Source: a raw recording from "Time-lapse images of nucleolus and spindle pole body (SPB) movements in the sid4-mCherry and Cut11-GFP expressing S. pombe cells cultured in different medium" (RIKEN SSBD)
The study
The authors filmed live Schizosaccharomyces pombe in five media (YEA with 3% glucose, YEA with 0.04% glucose, YEA with 3% glucose and NH4Cl, EMM, EMMG) to ask how nutrients affect movements in the nucleus. Each medium was imaged on a single day.

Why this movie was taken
It is one of several fields in YEA with 3% glucose, used here as the reference medium. Nobody chose it for a particular event, so it may be uneventful. Green is Cut11-GFP, nuclear envelope. Magenta, taken about 5 s later, is uncertain: the archive lists Sid4-mCherry (spindle pole body), but the dataset is named "nucleolus" and the labelled body is about 1 µm wide, so it is probably nucleolar. Overlap is white; cell bodies are only faint background. Single panel, 512 x 512 px, 0.16 µm per pixel; 60 frames, 30 s apart, 0 to 29.5 min. Sixteen wholly black frames are missing files, not events. Each frame is a maximum projection of 41 planes 0.2 µm apart, lightly smoothed, so depth is lost and envelopes may look like mottled discs. Contrast is fixed; bleaching and drift are uncorrected. No stimulus is recorded; temperature and time in medium are unknown.

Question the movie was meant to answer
How do the nuclei and the red-marked body move and change, if at all, over 30 min in this medium?

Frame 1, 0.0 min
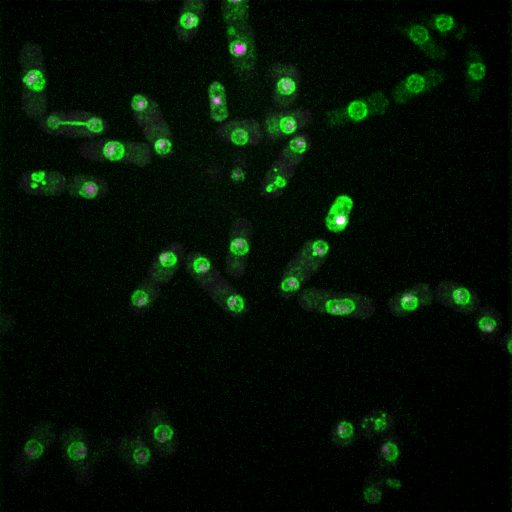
These are fission yeast, rod-shaped cells that grow at their tips and divide across the middle. *S. pombe* is known to undergo closed mitosis: the nuclear envelope stays largely intact while a spindle inside stretches the nucleus, so division needs extra membrane. Cut11-GFP, a membrane nucleoporin, outlines that envelope. The second marker fills a broad patch inside many nuclei, fitting a nucleolus better than a point-like spindle pole body. The experiment asks how nuclei and this body move and reshape in glucose-rich medium.

The population is unsynchronised. Many cells have one round nucleus about 3 µm wide, usually near mid-cell, as expected in interphase, where microtubules are known to centre it. One cell has an elongated envelope, probably in anaphase. Another, rather short cell is in late anaphase, with two daughter nuclei joined by a thin membrane bridge; one daughter is clearly smaller and dimmer than the other. Several pairs of separate nuclei lie near opposite ends of what look like single rods, probably after nuclear division but before the cells part.

A few cells look abnormal: Cut11 is clumped in some, spread through a small cell in another, and intensely bright throughout a third, probably from stress or death. Several nuclei in one group show little or none of the second marker, so they may lack it or express it weakly.

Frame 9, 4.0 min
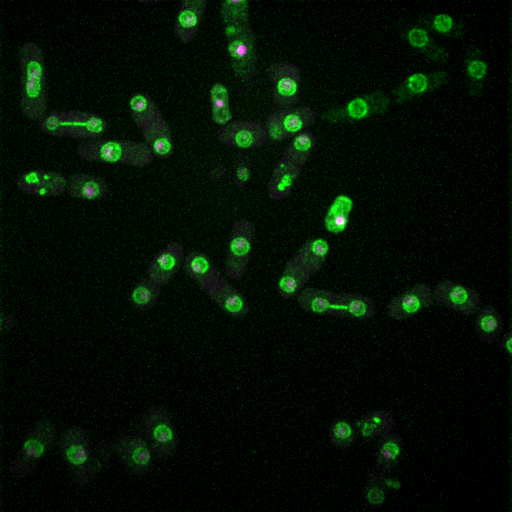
Two nuclei are being driven apart in closed mitosis, probably by anaphase B spindles whose unseen microtubules slide and grow. The elongated nucleus lengthens steadily from about 5 to 6.5–7 µm by 2 min, thinning as it goes. By 3 min it has become two round daughters joined by a thin Cut11-lined bridge, spanning about 9 µm at 4 min, which confirms anaphase. The continuous envelope suggests that membrane is added or redistributed, then drawn tightly around the spindle midzone.

A second nucleus, in the cell beside the late-anaphase one, is still compact at 0.5 min, oval by 1.5 min and about 6 µm long by 4 min. The already bridged pair barely separates further, so its spindle has probably nearly finished elongating, while its bridge remains uncut.

The second marker lies as broad patches inside both new daughters, fitting nucleolar material being shared out better than pole-tip spindle pole bodies. Interphase nuclei stay round; Cut11 clumps rearrange in the abnormal cells.

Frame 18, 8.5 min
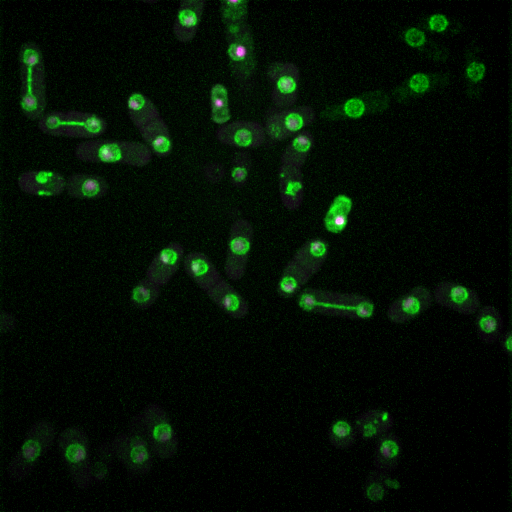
Both dividing nuclei are still undergoing anaphase B, with pole-to-pole elongation presumably driving their daughters toward opposite cell ends. The lower pair's centres separate from about 6 to 9 µm, more slowly after 6 min, as expected if the spindle is nearing full length. The second nucleus pinches into a dumbbell by 5.5 min, has two lobes joined by a short bridge at 6 min, and is about 7 µm apart centre to centre by 8.5 min. Both bridges stay continuous and Cut11-lined, so the envelopes have not yet separated. Patches of the second marker travel with the daughters.

The long-bridged pair stays about 6.5 µm apart. Its spindle may be limited by the shorter cell, or stalled; my earlier "nearly finished" is less certain.

The cell with clumped Cut11 swings about its junction with its neighbour between 7 and 8.5 min. This could be sisters parting as their septum is digested, or a loose contact giving way. Interphase nuclei remain round.

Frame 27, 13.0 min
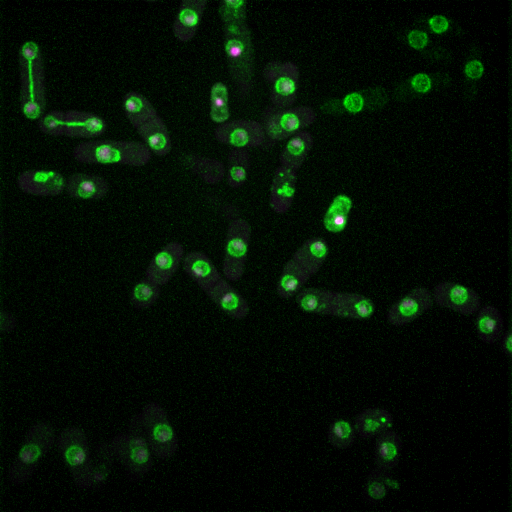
The lower anaphase pair completes nuclear division: its bridge is already broken mid-way at 9.5 min, with stubs left on both daughters. These shrink to Cut11 dots by 11 min and only faint specks by 13 min. In other fission yeast work, the envelope disassembles locally at the bridge, exposing the spindle to cytoplasmic factors that make it come apart (PMC9018073), so this is probably the same step. The daughters stay round and drift back by about half a micrometre, fitting loss of spindle push.

The upper-left pair continues anaphase B, from about 7.4 to a little over 9 µm, slowing after 11.5 min near the cell ends. Its bridge remains continuous.

The short pair stays near 6.5–7 µm, bridged since the start. By 13 min its bridge is pinched to about half its brightness only about 2 µm from the smaller daughter, where a faint line poor in cytoplasm crosses the cell. That line is probably an off-centre division septum, closing while the bridge persists.

In the cell below it, the interphase-like nucleus keeps a side bulge, perhaps an envelope deformation; it has not elongated as in anaphase. In a neighbouring sister pair the nuclei move from about 8 to 7 µm apart, fitting recentring after division.

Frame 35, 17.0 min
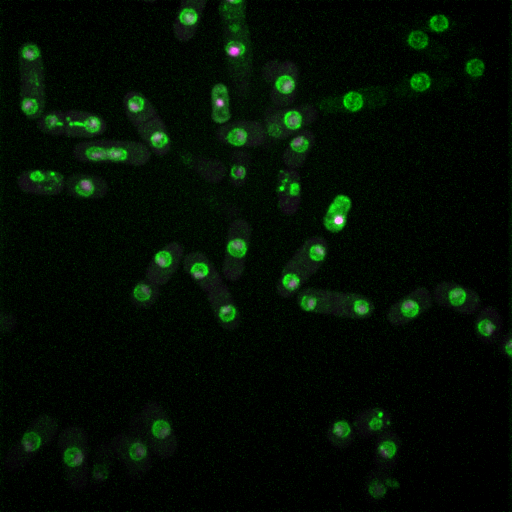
Two late-anaphase nuclei lose their bridges, but in different ways, while a third starts anaphase. In the upper-left pair the whole bridge is beaded by 14 min, is fragmented by 15 min and leaves only faint Cut11 specks by 17 min, so its envelope probably opens at several points. The daughters relax from just over 9 to about 8.6 µm apart, as the lower pair did, fitting spindle disassembly.

The short pair's bridge thins further where the off-centre line crosses it: it is a mere thread there by 15.5 min and is broken at that spot at 17 min, with a short stub on the smaller daughter and a long one on the larger. The line sharpens over the same minutes. The closing septum has therefore probably squeezed or cut a bridge that had outlasted its usual time, so the break need not mean that the spindle finished normally. In the lower and upper-left cells the bridge fails before any such line is clear.

The bulged nucleus I called interphase-like was probably already in mitosis: it lengthens from about 4.5 to 7 µm and by 17 min is pinching into two lobes, each containing the second marker.

A sister pair in the central group bends abruptly at its junction between 15 and 15.5 min, its nuclei moving apart with their cells. This probably reflects septum digestion, with turgor snapping the weakened wall open.

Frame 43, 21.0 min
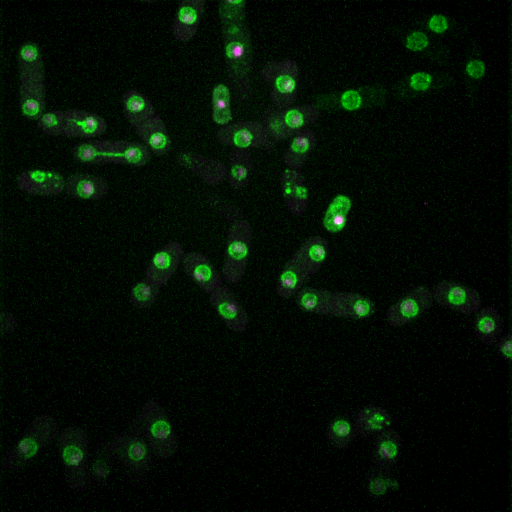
The third dividing nucleus goes through anaphase B, with its spindle probably pushing the poles apart and drawing the middle of the envelope into a tube. It is already a dumbbell with a short bridge at 18.5 min, its daughters' centres just over 5 µm apart, and they then separate more slowly to about 7.5 µm by 21 min. The Cut11-lined bridge lengthens unbroken, and both daughters carry the second marker.

The short pair does not rejoin. The smaller daughter's stub shrinks to a point, while the larger keeps a shortening stub at 21 min. This remnant is absorbed more slowly than the lower pair's, and the nuclei stay about 6.3–6.5 µm apart without clear recoil, as expected if a septum already separates them or the spindle was pushing weakly.

A central sister pair flexes back and forth at its junction: its nuclei are about 8.3 µm apart at 17 min, 9 at 19.5 and 7.2 at 21, while a notch deepens between the cells. That fits sisters hinging on a partly digested septum better than steady recentring.

In one abnormal cell at lower right, already clumped from the start, the rounded Cut11 cluster spreads into scattered foci from 19.5 min. This is probably a further rearrangement of clustered pore complexes or damaged membrane. Interphase nuclei elsewhere stay round.

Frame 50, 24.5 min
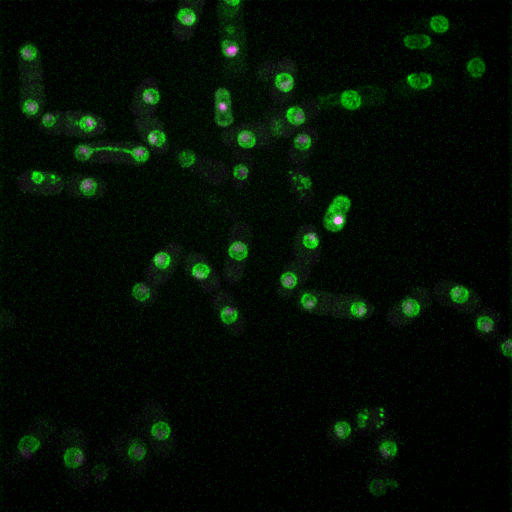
Two more nuclei, both in the group lacking the second marker, are probably starting anaphase. They stay roughly round until 22 min, then one stretches from about 3.7 to 4.5–5 µm and the other to about 4–4.5 µm, each narrowing as it lengthens. That suggests spindles pushing from inside intact envelopes, although at this length a passing deformation is possible.

The third dividing nucleus slows late in anaphase B: its daughters separate from about 7.5 to 8.2 µm in the first minute, then only to 9.2 µm over the next two and a half. The bridge thins, bows slightly from 24 min and stays unbroken, perhaps because the spindle is bending under load near the cell ends.

The short pair has nearly finished absorbing its remnant: the larger daughter's stub rounds up into a Cut11 dot by 22 min that is barely visible at 24.5 min, leaving two round nuclei.

Two central sister pairs swing at their junctions, one between 22 and 22.5 min and the other by 23.5 min, carrying their nuclei along. A faint line already crosses each pair before it bends, fitting septum digestion. The lower-right abnormal cell's Cut11 clumps now lie in two groups, without forming new envelopes.

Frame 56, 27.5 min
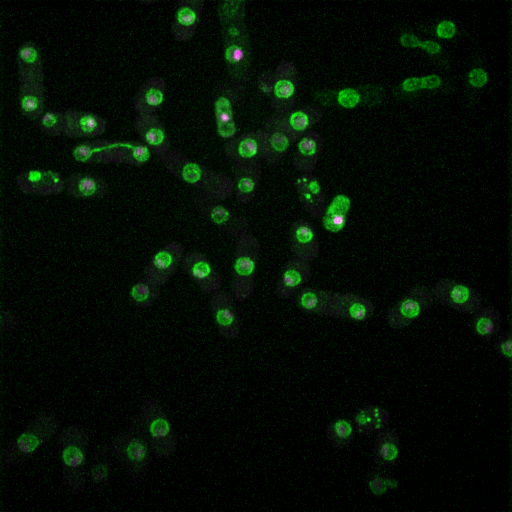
The two nuclei lacking the second marker are now clearly in anaphase, with spindles inside probably stretching their intact envelopes. By 26 min both are sausage-shaped, about 5 µm long; by 27.5 min they are pinched dumbbells of about 6.5–7 µm, the upper one with a short Cut11-lined neck. This rules out the passing deformation I allowed for.

The third dividing nucleus has nearly reached its limit: its daughters stay about 9.2–9.5 µm apart while the unbroken bridge arches more strongly. The bridge is therefore longer than the gap it spans, which fits a spindle still growing and buckling with its poles confined near the cell ends; extra membrane alone could also slacken it.

The upper-left daughters, steady for about ten minutes, now move inward from their cell ends, from about 8.7 to 7.8 µm apart. The cell outline hardly changes and a faint line marks its middle, so this fits nuclei recentring in the two new compartments.

In the central cluster, two dim, blurred nuclei become rings between 26 and 27.5 min as neighbouring cells shift, and a third that had been sharpening earlier becomes clear. These cells probably tipped or settled into the imaged depth as the cluster rearranged, so the nuclei are not newly formed. The clumped Cut11 nearby looks more consolidated, but the same movement may explain that.

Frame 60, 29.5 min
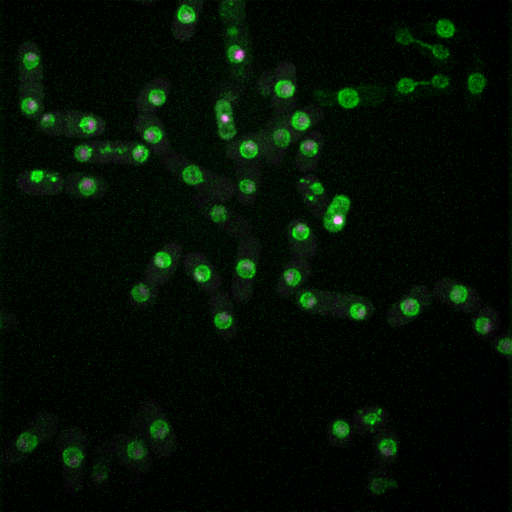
The third dividing nucleus completes division as its arched bridge fails. A gap opens about mid-way by 28 min and the bow flattens. The rest breaks into beads by 28.5–29 min, and by 29.5 min Cut11 fragments lie mainly between the daughters, detached from them. This resembles the beading of the straight upper-left bridge more than the single mid-way break and stubs of the lower pair, so opening at several points is probably one ordinary way for a bridge to end rather than a result of the arch. Loss of the bow fits release of a buckled spindle, though slack membrane breaking up would look similar. The daughters stay about 9 µm apart, without clear recoil so far.

The two nuclei lacking the second marker continue through anaphase B. Their daughters' centres separate from about 4 to 6.3 µm and 3.3 to 5.4 µm, while each neck is drawn into a thin, still-continuous Cut11-lined bridge, presumably around the spindle midzone.

The upper-left daughters keep recentring, from about 8 to 7.2 µm apart, with the upper nucleus leaving its cell end. The lower-right abnormal cell's clumps regroup into an irregular central cluster with a few foci beside it, but no closed envelope re-forms. Interphase nuclei elsewhere stay round.

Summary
Fission yeast divide their nuclei inside a largely intact, Cut11-lined envelope, probably pushed apart by a spindle not seen here. Six nuclei passed through part or all of anaphase. The lower pair stretched from 0 min and lost its bridge by 9.5 min; the upper-left one elongated from about 1.5 min, and its bridge beaded at 14 min and was in pieces by 15 min. Each reached a little over 9 µm between daughters, then relaxed by about 0.5–1 µm, fitting loss of spindle push. A short pair with unequal daughters, bridged from the start, stayed 6–7 µm apart; its bridge was pinched off-centre by 13 min and broke there at 17 min. A third full-length division pinched at 17 min, arched its bridge from 24 to 27.5 min and fragmented it from 28 min. Two nuclei lacking the second marker began to elongate between 22.5 and 24 min and were still bridged at 29.5 min. Most other nuclei stayed round. Several sister cells swung at their junctions, probably as septa were digested, and a few abnormal cells kept clumped Cut11.

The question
The movie answers this partly. Mitotic movement is clear: nuclei elongate, become dumbbells and separate to about 9 µm (0, 8.5, 17 and 24.5 min), while the second marker is shared between daughters as broad patches, as expected of nucleolar material. A slower movement follows division. The upper-left daughters moved from about 8.7 to 7.2 µm apart between 26 and 29.5 min while their cell outline hardly changed, and nuclei of three other sister pairs drew closer by about 1–1.6 µm over the first 22 min, fitting recentring in new cells.

Interphase nuclei mostly stay round and near their places. The second marker shifts between the nuclear centre and edge in some of them, but projection, cell movement and the 5 s channel delay prevent reliable measurement. One field in one medium cannot show a nutrient effect.

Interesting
1. The short pair divided asymmetrically, and its septum probably closed on a lingering bridge. One daughter nucleus is smaller throughout, and its compartment is about 40% of the cell's length. A line poor in cytoplasm sharpens at that boundary between about 10 and 15 min, and the bridge thins and breaks exactly there. In the lower and upper-left cells the bridge fails before such a line is clear. Confidence is high for the asymmetry and matching position, moderate that the septum cut the bridge, and low for why the spindle stayed short. Tagged tubulin and myosin ring, with a wall stain, would test it.

2. Bridges ended in two ways. The lower one broke mid-way and left stubs, whereas the straight upper-left bridge and the arched third one broke into beads along their length. Arching is therefore not needed for fragmentation. It may show a spindle growing between confined poles, or only slack membrane. The shapes are certain, the mechanism a guess. Other work describes local disassembly at the bridge, confined to its centre by stalks of the membrane protein Les1 (PMC9018073); imaging tubulin, Les1 and a nuclear import reporter would show whether beaded bridges open at several points.

3. The group lacking the second marker still divides, and two members enter anaphase nearly together. They may be related cells that lost or silenced the tag, or a contaminating strain. Confidence is low; genotyping and lineage imaging would help.

